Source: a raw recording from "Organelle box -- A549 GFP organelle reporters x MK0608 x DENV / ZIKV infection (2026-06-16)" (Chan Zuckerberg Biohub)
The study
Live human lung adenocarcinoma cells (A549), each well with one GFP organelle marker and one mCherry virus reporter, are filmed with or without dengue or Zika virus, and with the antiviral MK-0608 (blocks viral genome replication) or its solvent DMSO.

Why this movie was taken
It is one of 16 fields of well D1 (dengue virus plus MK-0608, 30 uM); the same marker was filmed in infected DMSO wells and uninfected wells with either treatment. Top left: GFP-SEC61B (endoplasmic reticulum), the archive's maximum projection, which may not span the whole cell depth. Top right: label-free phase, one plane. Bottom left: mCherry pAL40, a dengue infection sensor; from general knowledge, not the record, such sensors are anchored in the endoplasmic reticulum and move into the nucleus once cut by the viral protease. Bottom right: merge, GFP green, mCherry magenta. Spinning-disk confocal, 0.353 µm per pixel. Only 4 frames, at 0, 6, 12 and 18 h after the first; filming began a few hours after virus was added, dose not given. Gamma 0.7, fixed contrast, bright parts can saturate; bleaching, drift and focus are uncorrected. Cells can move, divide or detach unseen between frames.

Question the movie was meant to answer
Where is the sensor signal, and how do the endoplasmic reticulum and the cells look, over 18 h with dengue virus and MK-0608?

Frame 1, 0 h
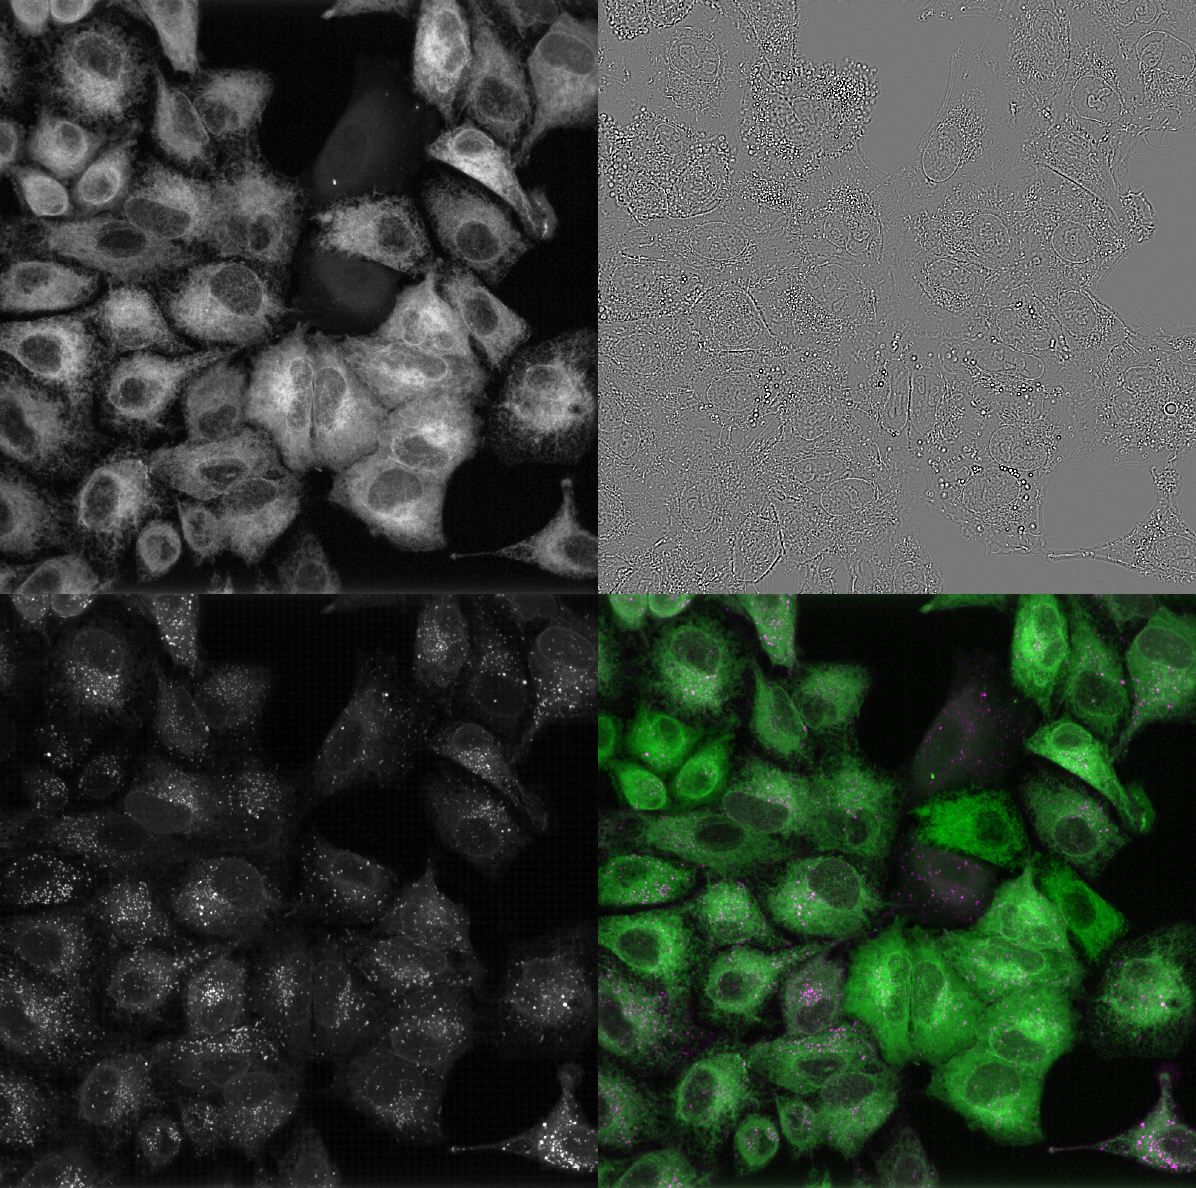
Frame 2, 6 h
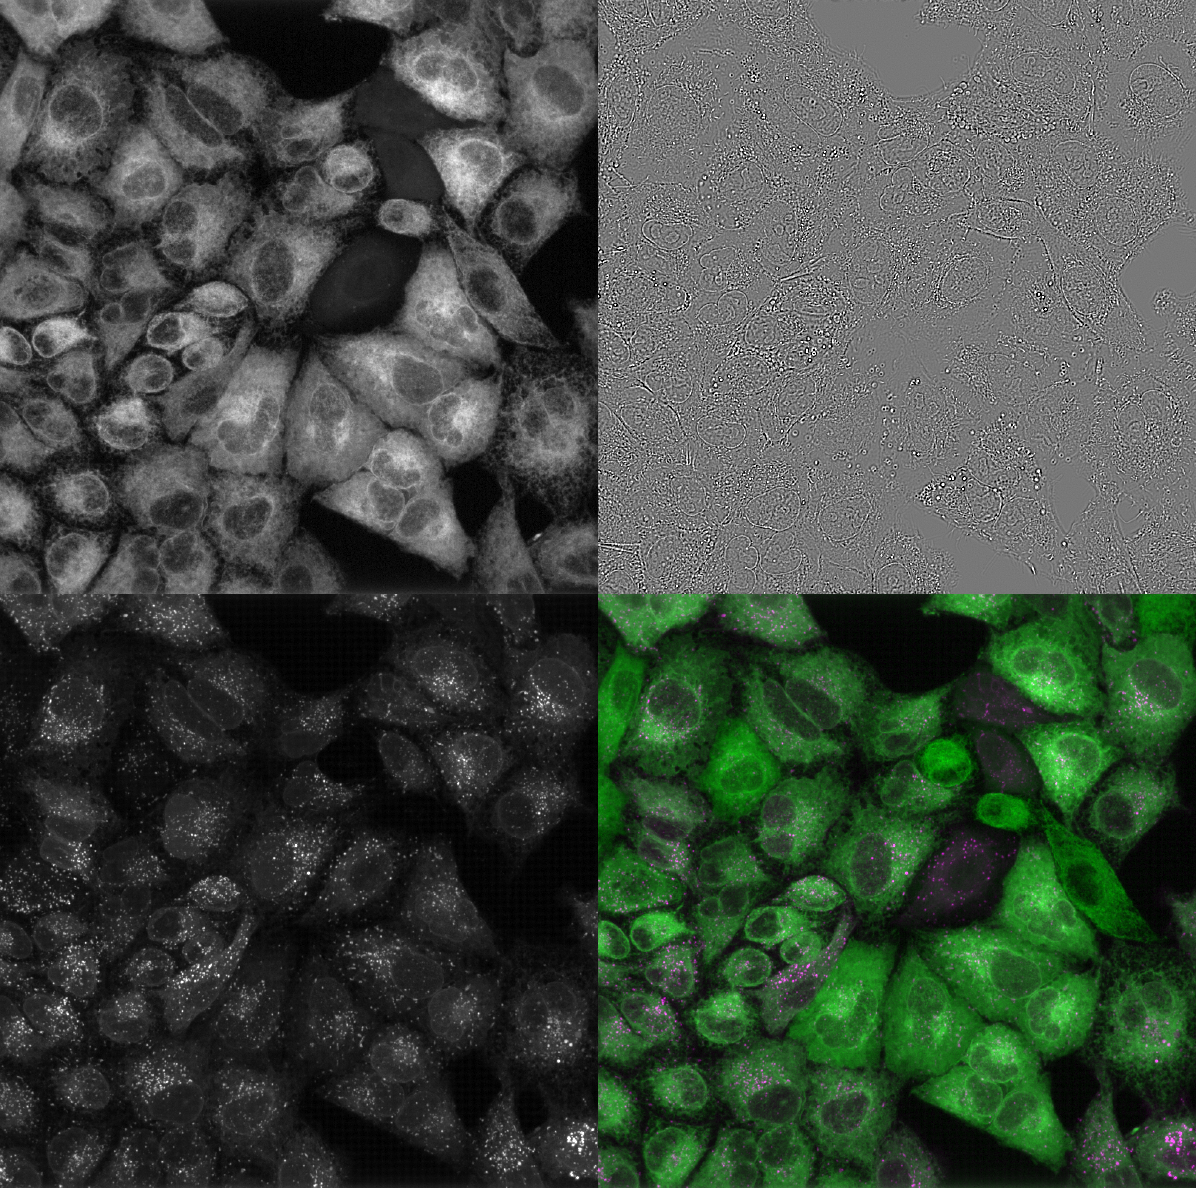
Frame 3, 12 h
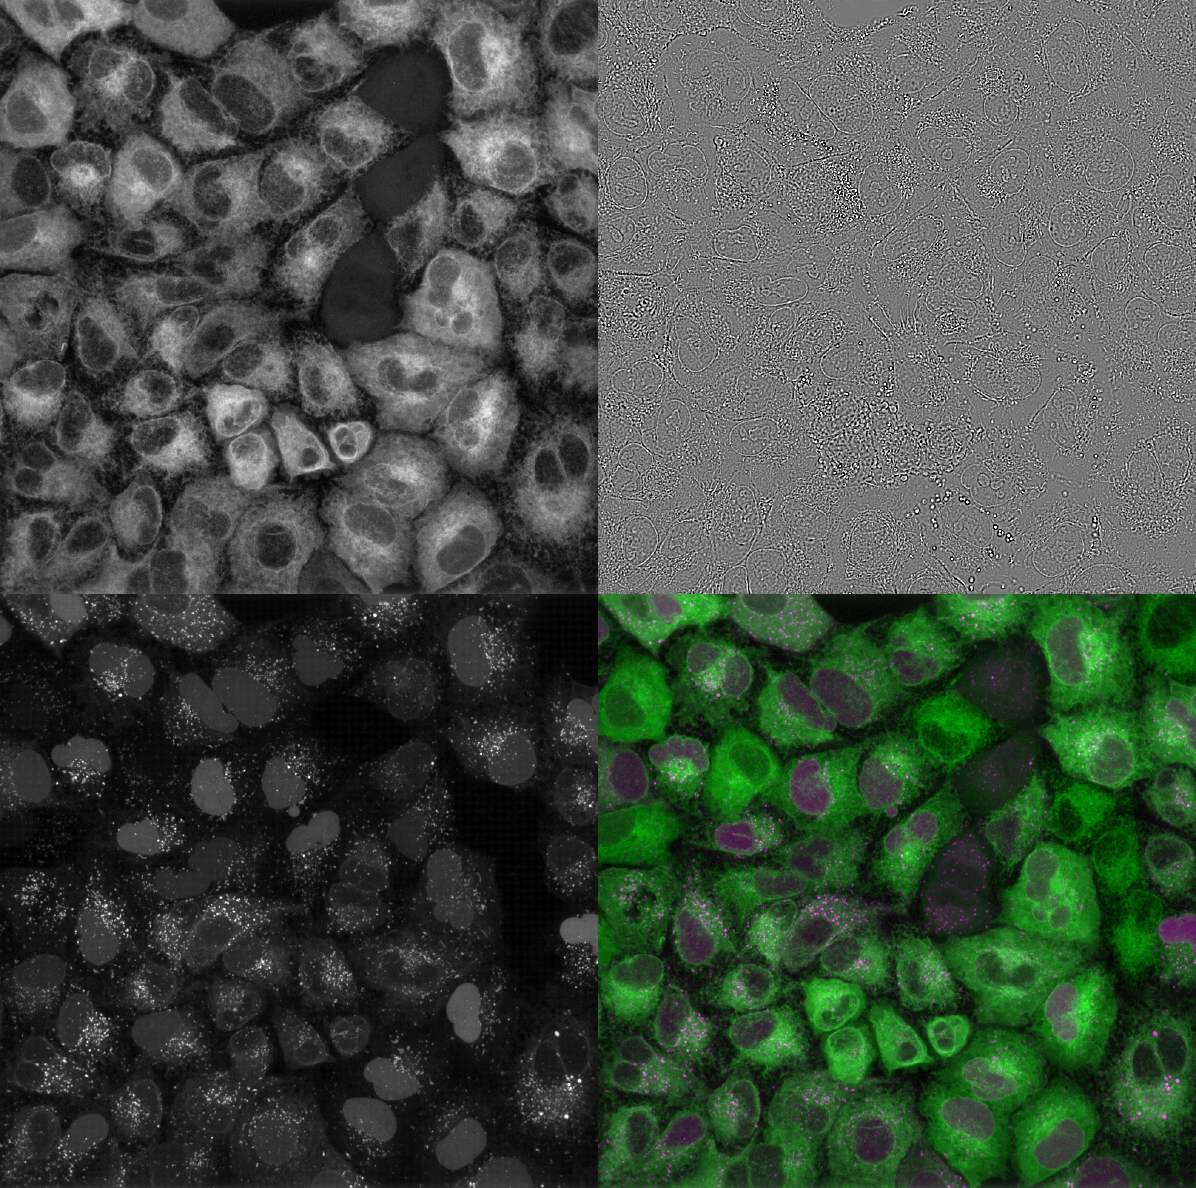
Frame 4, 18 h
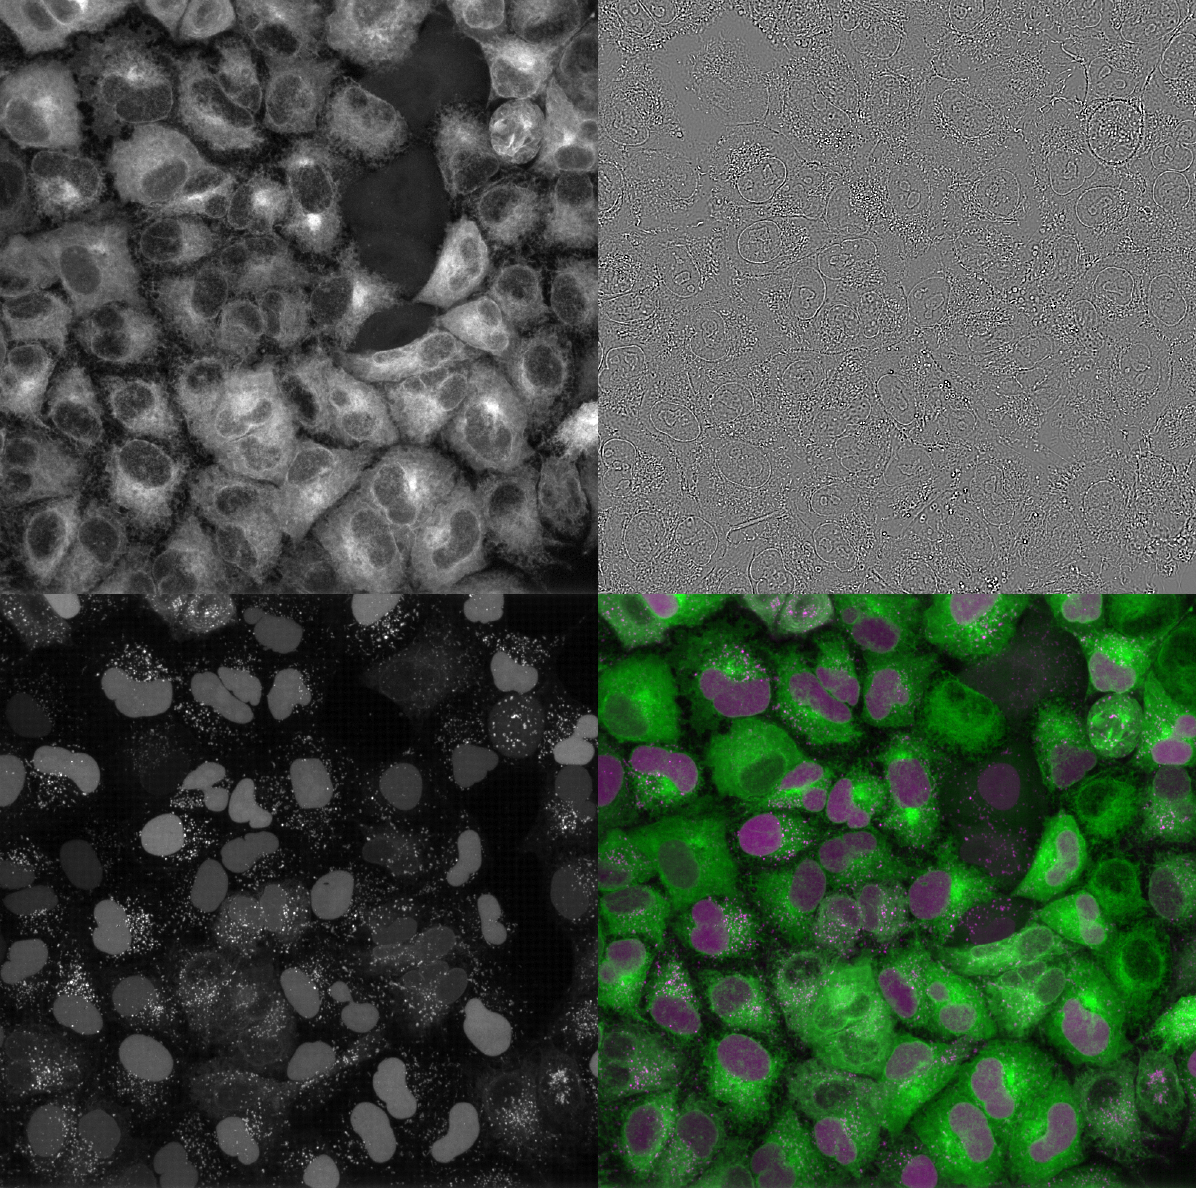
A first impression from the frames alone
Sensor release and the perinuclear SEC61B patch are not tightly coupled. Frames: at 18 h several cells with mCherry-filled nuclei have a compact, bright SEC61B patch against the nucleus. Other nuclei filled about as strongly sit in ordinary lacy ER. At 12 h many nuclei are already filled but dense patches are few, one being in a filled cell in the lower right of the field. Knowledge: the sensor should report protease, while flaviviruses gather ER when they build replication compartments. Inference: under a polymerase blocker, cells with protease but no patch could be those where translation of incoming RNA did the cutting, and cells with a patch could be those where replication escaped. It could equally be one sequence, with cutting first and ER gathering later, or patches missed by the projection.

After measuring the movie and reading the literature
Dengue sensor can fire without ER clumping
In two filmed fields of dengue-infected cells given a drug that blocks copying of the viral genome, only 7 of 69 sensor-positive nuclei at 18 hours had a dense clump of endoplasmic reticulum beside them by our measure, against 52 of 89 in two infected fields without the drug, so the sensor and the clump are not one and the same signal.

Dengue builds its replication sites from endoplasmic reticulum, and infected cells concentrate it beside the nucleus (PMC10754076). The mCherry sensor reports another step: cut by viral protease, it accumulates in the nucleus. The first reader saw that the two do not always go together in cells given MK-0608.

That is seen. At 18 h in the main movie 5 of 39 cleanly filled nuclei exceed the approximate baseline threshold for SEC61B concentration, and nuclei of similar brightness occur with and without a patch; at 12 h it is 0 of 16. The other drug field gives 2 of 30.

It is not unique to the drug. In two infected DMSO fields 37 of 74 filled nuclei pass at 12 h and 52 of 89 at 18 h, so many fail there too, and nuclear mCherry does not predict the patch (rho near 0). What differs is frequency. Hidden-label scoring gave a wider gap, 22/25 DMSO against 5/31 drug, but one scorer who had seen the fields judged tiles scaled by the same median. Uninfected fields showed no compact blocks by eye.

Some measurements speak against a clean separation. Compared with DMSO at 12 h, PI is lower with drug in dim and middling nuclei (2.27 vs 3.91; 2.41 vs 4.62) but not in bright ones (3.24 vs 3.38; 3.32 vs 3.36). Sensor and PI correlate in the second drug field (rho 0.46). A local-contrast index separates poorly. The brightest SEC61B disc is as bright in the main field as in DMSO (0.61 vs 0.57-0.63), so the ratio differs there through a higher median around it, from ER not having been gathered, higher SEC61B, or saturation capping DMSO.

The likeliest reading, which is inference, is an early, accumulating, saturating sensor and a later structural step that the drug holds back. At 6 h in DMSO 15 of 19 filled nuclei are below threshold, though most are dim. Delay alone may suffice: nothing was filmed between 6 and 12 h. The reader's incoming-genome class is less likely as the main cause, since filling rises late, but no RNA or NS3 was stained.

Projection could hide a patch in single cells; 6 h sampling prevents ordering events per cell; normalisation and saturation could produce part of the difference between wells. There is one well per condition.

FlavER (PMC9640912) reported sensor and perinuclear ER rising together without drug. What is left as new is the lower patch frequency in this drug well, expected if translation precedes replication sites. Frequent imaging with dose series, replicate wells, full stacks and NS3 and dsRNA staining would separate delay from threshold.

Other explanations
Percentages below overlap with the explanation above where said.
1. Pure delay along one sequence (drug 18 h resembles DMSO at about 8-10 h): about 45%, the simplest form of the lead. For: most filled DMSO nuclei at 6 h lack a patch; matched PI converges at high N. Against: drug N overlaps the 12 h DMSO range without as many patches. Not testable with 6 h spacing.
2. Two classes, incoming-genome translation only versus replication escape (the reader's first inference): about 15%. For: patched and unpatched nuclei coexist. Against: clean filled nuclei in the main movie rise from 16 at 12 h to 39 at 18 h, late for a single early round of translation, although slow accumulation could do it. Bimodality not tested.
3. Patches lost in the projection: about 10% as main cause. Cannot be excluded for single cells; fields processed the same way show patches at 52/89.
4. Normalisation, saturation, SEC61B expression or crowding: about 20% for part of the between-well difference (see equal absolute disc brightness in the main field). It does not remove the visible compact blocks.
5. Drug effect on ER independent of virus: one uninfected drug field looks like the uninfected DMSO field; weak test.

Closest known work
Nearest, PMC9640912 (opened): FlavER. Same: ER-anchored protease sensor with nuclear signal plus ER marker, live dengue infection; translocation from ~8 h after infection, half-maximal ~14 h; perinuclear ER rises. Differs: U2OS, no polymerase inhibitor, and a strong positive correlation of sensor and perinuclear ER (text for Fig. 8B, figure not viewed). Left as new: lower frequency of ER patches among sensor-positive nuclei in the drug well, in 2 fields of 1 well.

PMC10754076 (opened in passages): flaviviruses gather ER into a perinuclear compartment, with formation and viral RNA rising together from 16 h for ZIKV; DENV also replicates there. Differs: no protease sensor, no nucleoside inhibitor in the passages read.

PMC6714791 (opened in passages): tick-borne encephalitis virus proteins remodel ER without RNA replication, so replication itself need not be required if protein is abundant.

PMC11271582 (opened in passages): separates dengue protein expression from replication-organelle formation, with an NS4B inhibitor; no single-cell sensor timing in the passages read.

PMC4862633 (abstract only): 7-deaza-2'-C-methyladenosine inhibits Zika replication.

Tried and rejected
A segmentation from GFP holes plus mCherry picked up gaps between cells and was dropped. A stricter filter on it, later replaced because it loses nuclei overlain by ER, gave PI 2.45/1.95 (n 15, 15) for drug 18 h and 3.27/4.12 (n 23, 19) for DMSO 18 h. The local-contrast index was kept in the report although it discriminates poorly. Tracking from 12 to 18 h was by eye only: (144,243) at 12 h (N 0.16, PI 3.5) may be another cell, and the cell at (163,240) at 18 h more likely comes from near (144,243), but no link was verified, so no per-cell order is claimed. A two-class test, an absolute-scale blind score and a second scorer were not run.

